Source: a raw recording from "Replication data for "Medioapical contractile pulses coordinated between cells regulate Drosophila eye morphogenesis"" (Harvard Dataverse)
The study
The authors film the apical surface of the retina in intact Drosophila pupae, through the opened pupal case, during lattice remodelling. Each ommatidium has four central cone cells and two primary pigment cells, framed by secondary (edge) and tertiary (corner) lattice cells and bristles. The collection covers wild-type eyes with F-actin and myosin II reporters, laser ablation in single lattice cells, and Rho1-overexpressing eyes with F-actin, active-Rho1 or RhoGAP71E reporters.

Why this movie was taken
It is one of several recordings of F-actin in eyes overexpressing Rho1 (per the paper, transiently with GAL4/GAL80ts; induction time not given), to set beside wild-type eyes. Grey is Utr-GFP, which labels F-actin. Single panel; 170 frames, about 6.3 s apart, 0 to about 17.7 min; 0.085 µm per pixel, field about 48 by 45 µm. No stimulus during recording is listed. Exact age is not in the file (the paper's measurements are at 28 h after puparium formation). Each frame is one plane, probably a projection of a thin apical stack, so depth is lost. Brightness may change with bleaching or focus and is not comparable between movies.

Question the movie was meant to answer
How do F-actin and the apical shapes of lattice cells behave over time when Rho1 is overexpressed?

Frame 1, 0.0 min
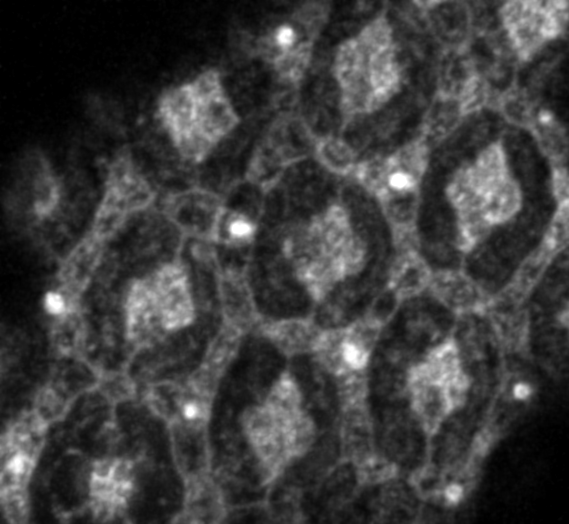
The Drosophila pupal retina is a packed epithelium in which each ommatidium holds four cone cells, wrapped by two primary pigment cells and framed by lattice cells shared with its neighbours. As the lattice remodels, its cells must narrow and adjust their contacts while holding the sheet together. In wild-type eyes, a medial apical actomyosin pool in lattice cells is known to pulse from about 26 h, which they need for their final shape (PMC12848579). Rho1 can drive such pulses through Rok, which activates myosin II, and through the formin Dia, which assembles F-actin. Raising Rho1 tests whether extra input strengthens, prolongs or disorganises that cycle.

The basic pattern survives the overexpression so far. Utr-GFP marks a dense apical F-actin meshwork across the cone cells, a sparse one in the large primary cells, and intermediate, uneven levels in the lattice. The intense spots in the lattice are the actin-rich bristles. Lattice cells differ markedly from one another: some are narrow strips with actin across the apex, whereas others, including cells beside the central bristle, are rounder, with a cortical rim around an actin-poor centre. These may be different phases of contraction and relaxation, or lasting differences in shape and Rho1 level; one frame cannot tell. The tissue fades at two opposite edges of the field, probably because the curved surface leaves the imaged slice. 'Marginward' here means toward the nearer faded edge and 'interior' away from it; the true eye margin is not shown.

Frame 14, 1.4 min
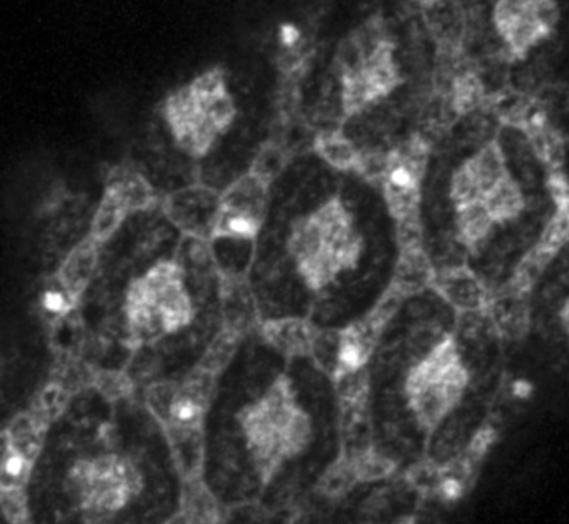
Lattice cells are switching between actin-poor and actin-filled apices within about a minute, so at least some of the differences seen at the start were passing states, not fixed traits. The two cells flanking the central ommatidium's marginward bristle show it best. Both begin actin-poor; from about 0.8 min the one above the bristle gains medial F-actin and is well filled by 1.4 min, while the one below stays empty and widens into a rounded apex with a sharp, thin rim. Beside the opposite bristle, between the central ommatidium and its upper interior neighbour, another rounded, actin-poor cell fills and narrows into a strip, and the ring-like cell below it fills with meshwork. Neighbours are therefore out of phase, so a contracting cell may stretch the one beside it.

Assembly with narrowing fits a Rho1-driven actomyosin pulse through Dia and Rok, but neither myosin nor active Rho1 is visible here. Cone cells fluctuate too: the central ommatidium's marginward one thins medially until about 0.7 min, then regains most of its F-actin by 1.4 min. Excess Rho1 has evidently not locked these cells in contraction; whether it changes pulse strength or duration needs wild-type comparison.

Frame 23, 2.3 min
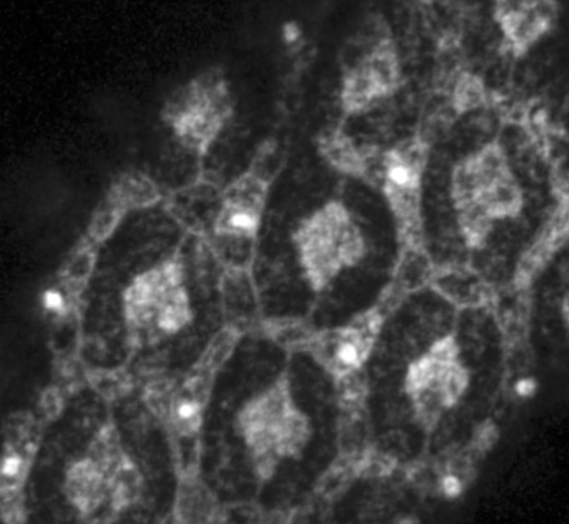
The opened lattice cells are now re-entering an actin-rich phase. The cell under the central ommatidium's marginward bristle, which had relaxed to a cortical rim, stays largely empty until about 1.9 min. Its medial F-actin then starts to rise and its apex shortens slightly, but at 2.3 min its centre is still dim and only partly rebuilt. A rounded cell beside the bristle at the ommatidium's lower edge, which had opened by about 1.3 min, also fills and closes down. Conversely, the cell that had filled below the interior-side bristle again shows a clearer rim and an actin-poorer centre.

Relaxation is therefore reversible in at least some of these Rho1-overexpressing cells, which still cycle out of step. Refilling across the whole apex suggests new assembly, probably through Dia, or recruitment of a medial network that myosin then tightens. Compression by neighbours could also crowd actin, but the small change in apical size makes that a weak explanation. The fading lattice and cone cells near the margin probably reflect the surface leaving focus.

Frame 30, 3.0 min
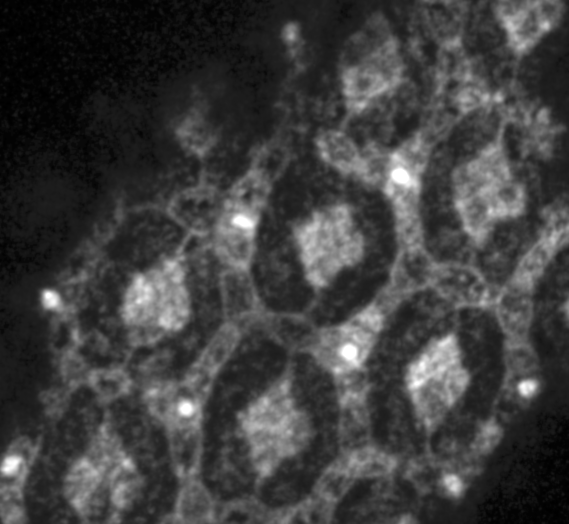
The lattice keeps cycling out of step, with one cell releasing its actin network while a nearby cell builds its own. At the lower edge of the central ommatidium, an actin-rich strip gradually clears from about 2.5 min. By 3.0 min it is a more open, actin-poor apex with a thin cortical rim, as expected if the medial network disassembles while the junctional actin stays. The lattice cell around the adjacent bristle remains actin-rich, so the loss is local to that cell rather than a focus change.

The cell under the marginward bristle continues to fill, and by 3.0 min its medial F-actin is more than twice as bright as at 1.9 min. Its apex shrinks only a little meanwhile, which favours assembly or recruitment over crowding and suggests that F-actin level and apical area need not change in lockstep. Farther toward the margin, cone cells and lattice strips fade together, more consistent with the surface leaving focus than with coordinated relaxation.

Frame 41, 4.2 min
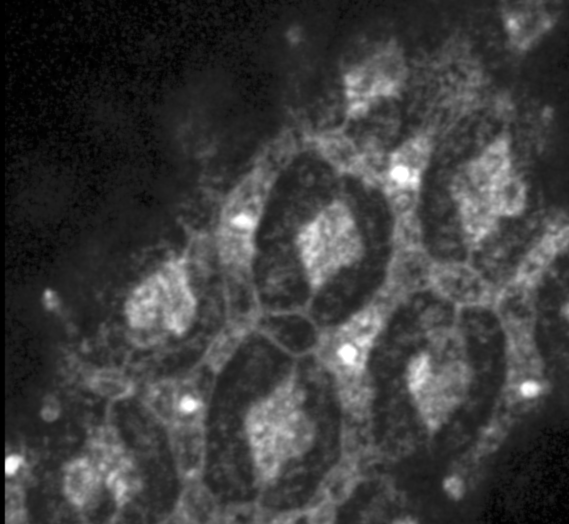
The lattice cell at the lower edge of the central ommatidium completes the relaxation that began around 2.5 min. Its remaining medial F-actin clears by about 3.6 min and its apex rounds out, leaving a sharply defined junctional rim. Loss of the medial network probably removes inward pull, while the separate junctional pool keeps the cell attached. The lattice cell around the adjacent bristle stays actin-rich throughout, so relaxation still does not spread to every neighbour.

Below the interior-side bristle, the ring-like cell that had emptied by 2.3 min gradually refills, with little obvious narrowing. This suggests repeated filling in one cell, though the interval is too coarsely followed to give a period.

Cone cells also act individually: in the ommatidium next to that bristle-associated cell, the upper cone cell loses much of its apical actin from about 3.6 min, while its marginward partner stays intense. Such contrast favours local actin turnover over a general focus change, although a small local dip remains possible.

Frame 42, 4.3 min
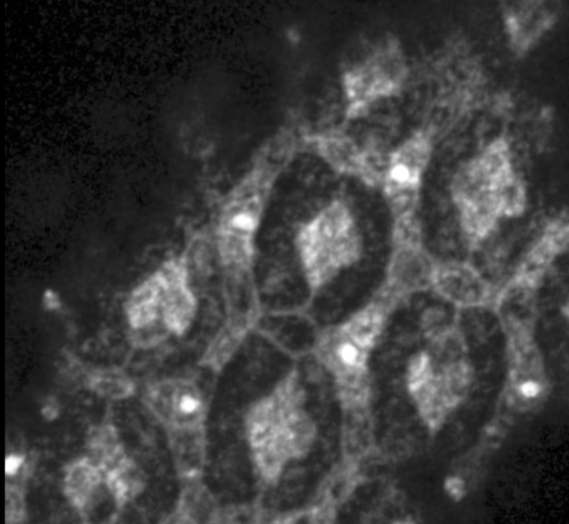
Little changes over these few seconds, which is expected if lattice pulses take tens of seconds or longer. The relaxed cell at the lower edge of the central ommatidium keeps its thin junctional rim and nearly empty apex, so the cell holds its relaxed state at least briefly instead of refilling at once. The lattice cell around the adjacent bristle remains actin-rich.

The ring-like cell below the interior-side bristle now shows a smoother outline around a faint, even medial signal. It is therefore only partly filled, and the difference is too small to call a new relaxation. In the ommatidium beside it, the upper cone cell's apical F-actin stays sparse and looks slightly patchier, while its marginward partner remains dense. That persistent contrast supports cell-by-cell control of actin turnover, although Utr-GFP alone cannot tell reduced assembly from faster disassembly.

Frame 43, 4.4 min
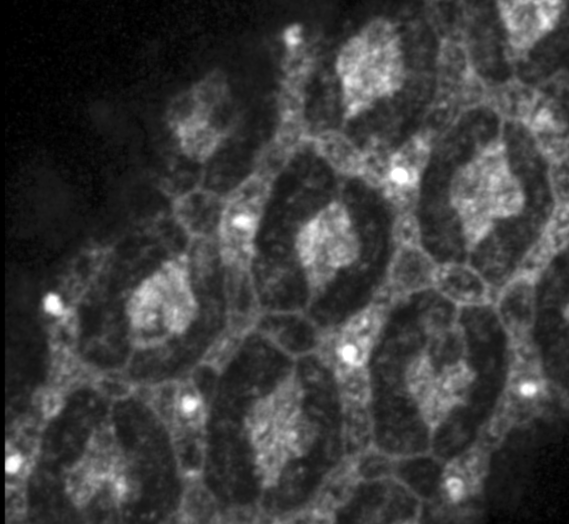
The retina probably did not change much across this single step. Cone cells, primary cells and lattice cells along the whole margin regain sharp F-actin outlines at once, while bristles and junctions stay in place. Simultaneous assembly across so many cells is implausible, so the imaged depth was most likely reset onto the curved apical surface. Even the well-focused central cells change about as much as over three to six ordinary frames, so a short pause during refocusing is possible. The earlier marginal fading was thus mainly loss of focus, and those cells kept their actin.

The sharper plane also tests the earlier readings. The relaxed lattice cell at the lower edge of the central ommatidium still has a thin junctional rim around an actin-poor apex, and the upper cone cell nearby remains sparse beside denser partners. Both states therefore look genuine. Newly resolved marginal lattice cells likewise range from rimmed, actin-poor apices to meshwork-filled ones, so Rho1 overexpression leaves varied states there too. Small intensity differences across this step, including the slightly dimmer cone cells, should not be read as turnover.

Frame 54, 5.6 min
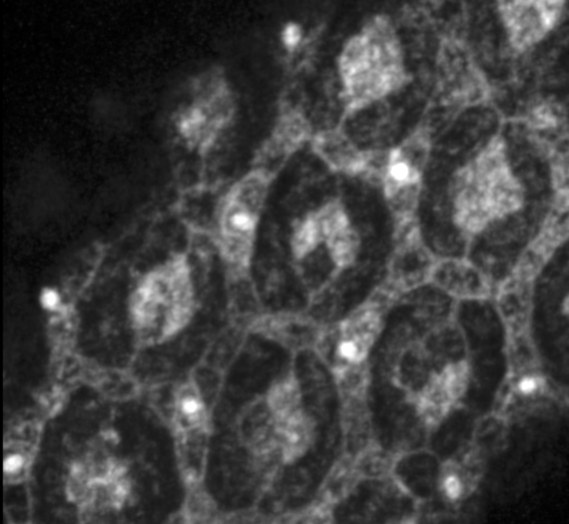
The relaxed lattice cell at the lower edge of the central ommatidium has begun a new actin-rich phase. Its medial F-actin starts to return around 4.6 min, and by 5.6 min its rounded, rimmed apex has flattened into a meshwork-filled strip. This cell has now gone from filled to empty and back in about three minutes. Here narrowing accompanies filling, as expected if a rebuilt medial network pulls on the junctions, although myosin is not visible.

Cone cells move the other way, one at a time. The lower cone cell of the central ommatidium clears mostly between 4.6 and 5.0 min. In the ommatidium beside the adjacent bristle, the marginward cone cell, previously dense, empties more gradually, joining its already sparse upper partner. A cone cell in the ommatidium below follows after about 5.3 min. Their partners stay dense and the rims remain, so medial actin is probably being disassembled locally while junctional actin persists. Whether excess Rho1 promotes these losses needs wild-type comparison.

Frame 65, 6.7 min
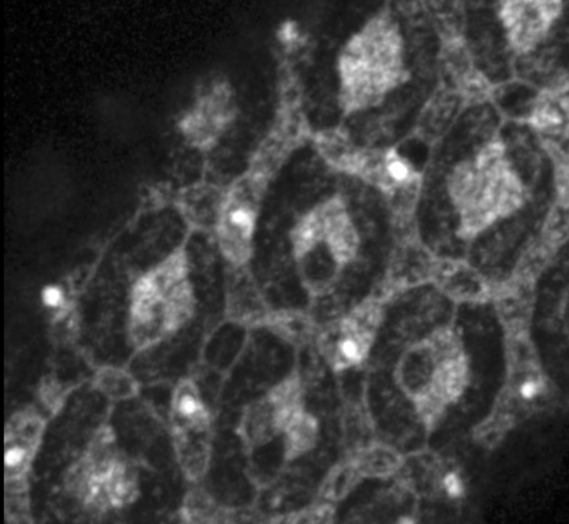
Several lattice cells are releasing their medial F-actin while others rebuild it. Beside the bristle between the central ommatidium and its upper interior neighbour, a tiny actin-poor apex appears by 5.8 min and widens steadily until 6.7 min. A corner cell at that neighbour's upper tip opens from about 6.1 min, and a rounded cell marginward of the lower ommatidium also clears. Surrounding actin stays sharp, so these are probably local relaxations. The bristle-side opening is unusually dark, however, so its membrane may also bulge out of the imaged slice. Conversely, an empty cell beside the lowest interior-side bristle gradually regains meshwork.

Cone cells show the same reversibility. In the ommatidium with two sparse cone cells, the upper one refills by 6.7 min while its marginward partner remains sparse. In the ommatidium below the central one, the lower cone cell clears from about 6.1 min as its marginward partner partly recovers. Excess Rho1 thus still permits medial actin loss and recovery in individual cells.

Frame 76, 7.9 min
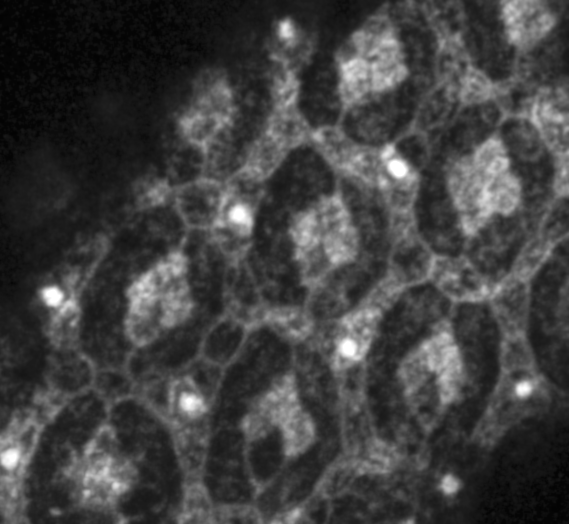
Cone cells are rebuilding medial F-actin they had lost. The central ommatidium's lower cone cell, empty since about 5.0 min, refills gradually and is nearly continuous with its partners by 7.9 min. In the neighbour beside the interior-side bristle, the sparse marginward cone cell recovers by about 7.6 min, just before its lower partner begins to clear. One ommatidium therefore loses and regains actin cell by cell. The lower cone cell in the ommatidium below stays empty.

Adjacent lattice cells take opposite courses where the central ommatidium meets its interior neighbours. One rounds up and loses medial actin by about 7.3 min as the ring-like cell beside it fills. A contracting cell may be stretching its relaxing neighbour, although independent Rho1 pulses could look the same.

The dark opening beside the upper bristle shrinks and dimly refills after about 7.4 min, and the corner cell at the upper interior ommatidium's tip closes. Both relaxations were thus temporary, although subsidence of a bulge could also contribute to the bristle-side change.

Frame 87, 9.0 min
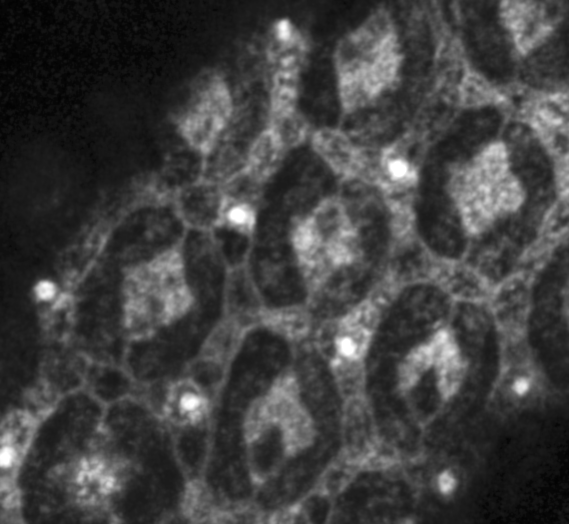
Lattice cells continue to exchange states, and one rounded cell goes through a clear filling and narrowing phase. This corner cell, between the central, marginward and lower ommatidia, has an actin-poor apex at 7.9 min. Its medial F-actin rises from about 8.0 min, and its apex narrows in step, from about 3.6 to 3.0 µm across by 9.0 min, when it is a filled strip. The overlap fits a medial network that pulls on the junctions while it is being built, perhaps through Dia and Rok-driven myosin, though neither is visible.

Meanwhile, the cell under the central ommatidium's marginward bristle, apparently the one that filled by 3.0 min, opens again from about 8.4 min into a very dark apex, so displacement out of the slice may contribute. The lattice cell below the next bristle down also clears to a rim.

Cone cells keep turning over singly. The central ommatidium's upper cone cell thins medially from about 7.8 min, and the lower cone cell of its interior neighbour finishes clearing. The long-empty cone cell in the ommatidium below may be starting to refill.

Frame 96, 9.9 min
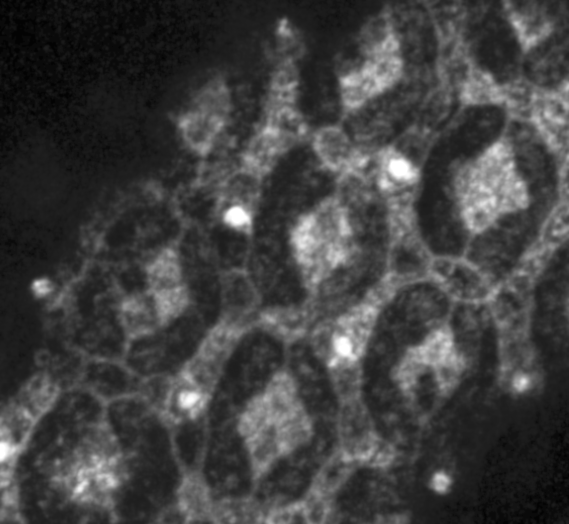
Cone cells continue to lose and rebuild medial F-actin one at a time. The long-empty lower cone cell of the ommatidium below the central one, which began clearing near 6.1 min, refills and nearly matches its partners by 9.8 min. The central ommatidium's upper cone cell also regains part of its meshwork, so its recent loss was brief. Conversely, in the marginward ommatidium, the outermost cone cell thins from about 9.3 min and is an actin-poor patch by 9.6 min. Its margin is softening as focus drifts, but dense adjoining partners argue for local disassembly.

Lattice cells also take opposite courses. A small rounded cell beside the bristle below the marginward ommatidium fills from about 9.3 min and merges visually with an actin-rich strip. The cell between the two interior neighbours instead widens into a rimmed, actin-poorer apex, consistent with loss of medial tension. The very dark apex under the marginward bristle becomes faintly actin-positive without closing: early reassembly, or a bulge returning to the imaged slice.

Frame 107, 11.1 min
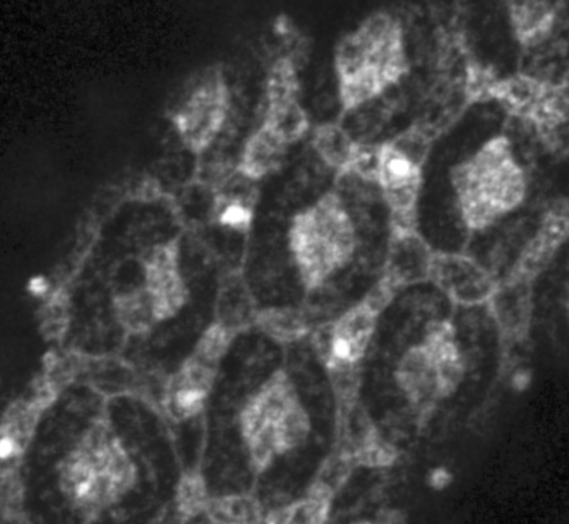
Several cells are rebuilding medial F-actin as others stay empty, so the cycling continues. The lower cone cell of the central ommatidium's lower interior neighbour, cleared by about 9.0 min, regains meshwork from about 10.4 min and is filled, though still dimmer than its partners, by 11.1 min. A cone cell in the ommatidium above the central one also fills. In the marginward ommatidium, the outermost cone cell stays actin-poor as its surroundings sharpen, which supports genuine local loss there.

The lattice cell between the marginward ommatidium and the one below it fills from about 10.4 min and flattens into a strip, consistent with a new medial network pulling on its junctions. Between the central ommatidium and its interior neighbours, a small cell instead rounds up and opens; an adjacent, already open cell also rounds but slightly gains medial actin, so shape and actin level are not strictly coupled.

Rims and bristles on the interior flank fade together, probably from defocus rather than junctional actin loss.

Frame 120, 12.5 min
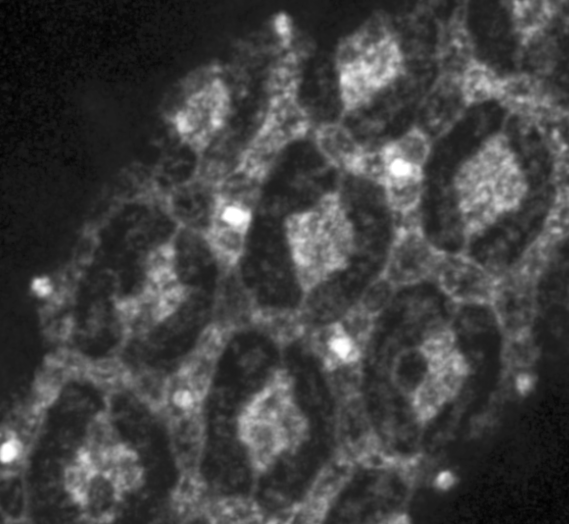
Individual cone cells keep clearing medial F-actin while their partners hold it. In the central ommatidium's lower interior neighbour, the marginward cone cell thins from about 11.3 min and is a sharply bounded, actin-poor apex by 12.0 min. The lower cone cell, which has just refilled, stays dense, as does the surrounding meshwork, which favours local disassembly over defocus. The lowest marginal ommatidium's lower cone cell also clears, mostly after 12.3 min.

Lattice cells trade states too. The very dark apex under the central ommatidium's marginward bristle becomes a clear ring by 11.7 min, then shrinks and gains medial F-actin from about 11.9 min, resuming the recovery that had stalled at 9.9 min; a small rim with a dimmer centre remains at 12.5 min. Reassembly probably rebuilds medial tension, although return of a bulge could contribute. The open cell between the interior neighbours fills and flattens. Close by, an actin-rich strip beside the interior-side bristle thins, leaving a small rounded apex by 12.5 min, possibly relaxing as its neighbour contracts, though independent pulses would look similar.

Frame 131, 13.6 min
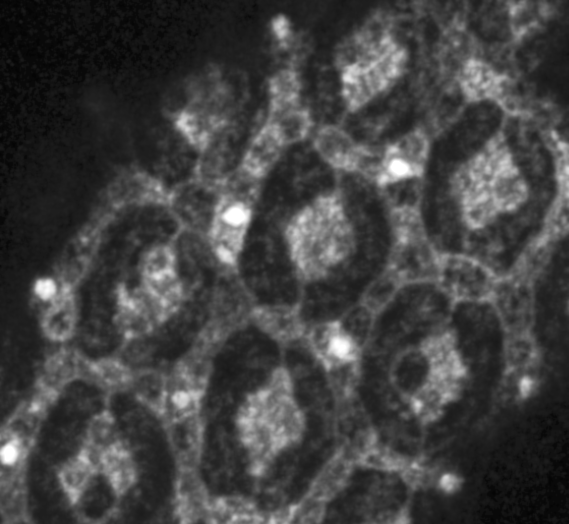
Lattice cells around the central ommatidium keep swapping states. Under the marginward bristle, the small rim still visible at 12.5 min fills by about 13.0 min, completing that cell's recovery. Under the opposite upper bristle, a lattice cell instead loses medial F-actin from about 13.0 min and becomes a dark, rimmed apex. The cell between the interior neighbours reopens into a rounded ring with a patchy centre, only about a minute after flattening, and a small apex beside the lower bristle also clears. Above the central ommatidium, a uniform actin-rich strip resolves into rimmed cells with dimmer centres, which suggests partial medial disassembly with junctional actin retained.

The lower interior neighbour's empty cone cell widens while keeping its rim, perhaps because reduced medial tension lets its denser partners stretch it. The lowest marginal ommatidium's lower cone cell also finishes clearing. Faint F-actin patches in two primary cells fade, so these cells may have weak medial turnover too, in line with the medial actomyosin pulses reported in primary cells (PMC12848579).

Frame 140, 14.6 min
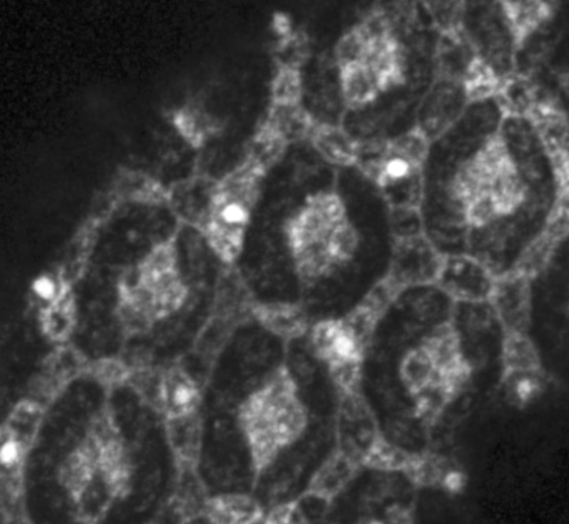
Several cells that were empty a minute ago are rebuilding medial F-actin while their neighbours release it. In the central ommatidium's lower interior neighbour, the opened cone cell shrinks and partly refills, mainly from 14.0 min, leaving a small, dim ring. Renewed medial tension probably narrows it, though its partners may also have stopped stretching it. The lowest marginal ommatidium's lower cone cell regains some meshwork too, and in the ommatidium above the central one a cone cell looks thin at about 14.2 min.

Among lattice cells, the two small apices beside the lower interior-side bristle fill and merge into an actin-rich strip. Below the upper bristle, a continuous strip instead becomes a row of rimmed cells with dimmer centres. Much of this appears in one step at about 14.3 min, when outlines and brightness shift across the whole field, so refocusing or a short pause exaggerates its abruptness; the larger of these cells goes on losing actin afterwards, which supports real relaxation. Refilling and clearing side by side fit mechanical coupling or independent pulses.

Primary-cell outlines on the upper interior side sharpen in the same step, and cone cells at the upper margin fade, probably because of focus.

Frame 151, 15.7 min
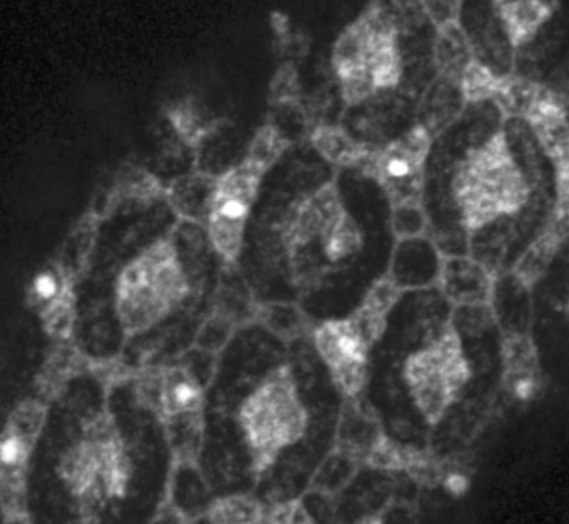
The central ommatidium is losing medial F-actin from several cone cells together, rather than from a single cell as in most earlier episodes. The lower cone cell thins first, from about 15.0 min, and the upper and marginward cells follow by 15.5–15.7 min, leaving the interior one densest. The cluster's lower edge also spreads as it dims, suggesting that falling medial tension lets these apices widen. Nearby lattice outlines stay sharp, so local disassembly is likelier than defocus, though a shared dip in this cluster could contribute.

Other cone cells rebuild: the lower interior neighbour's small ring fills by about 15.5 min, and the lowest marginal ommatidium's lower cell also refills.

Among lattice cells, the one below the upper bristle fills by about 15.0 min, while a cell two places below it clears and rounds into a dark ring by 15.3 min. The strip under the central ommatidium also thins to rims. Opposite states so close together again fit coupling or independent pulses.

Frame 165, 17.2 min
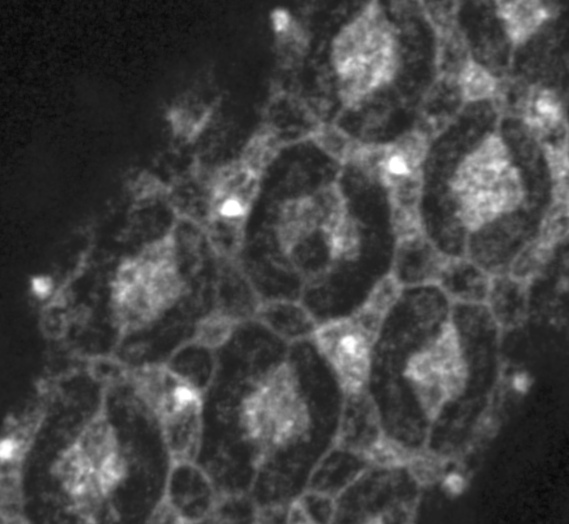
Medial F-actin is returning to most of the central ommatidium's cone cells, so their near-simultaneous loss was temporary. The upper and marginward cells gradually regain meshwork after about 16.4 min, and the cluster's spread lower edge draws back. The lower cone cell stays actin-poor yet shrinks modestly from about 16.5 min, leaving a more sharply rimmed apex by 17.2 min. Its shrinkage with little visible refilling suggests that recovering partners or junctional tension compact it, although sparse medial actin may go undetected.

The lattice cells below the upper bristle also recover in turn: the small ring fills into a strip by about 16.4 min, then the dark ring below it shrinks and dimly refills by 17.2 min. At the corner between the marginward and lower ommatidia, one small cell fills by 16.4 min as its neighbour opens into a dark apex that keeps widening until about 17.0 min. Filling and opening overlap, which fits stretching by a contracting neighbour, but independent Rho1 pulses remain possible. The strip under the marginward bristle meanwhile clears to a dim, rimmed apex.

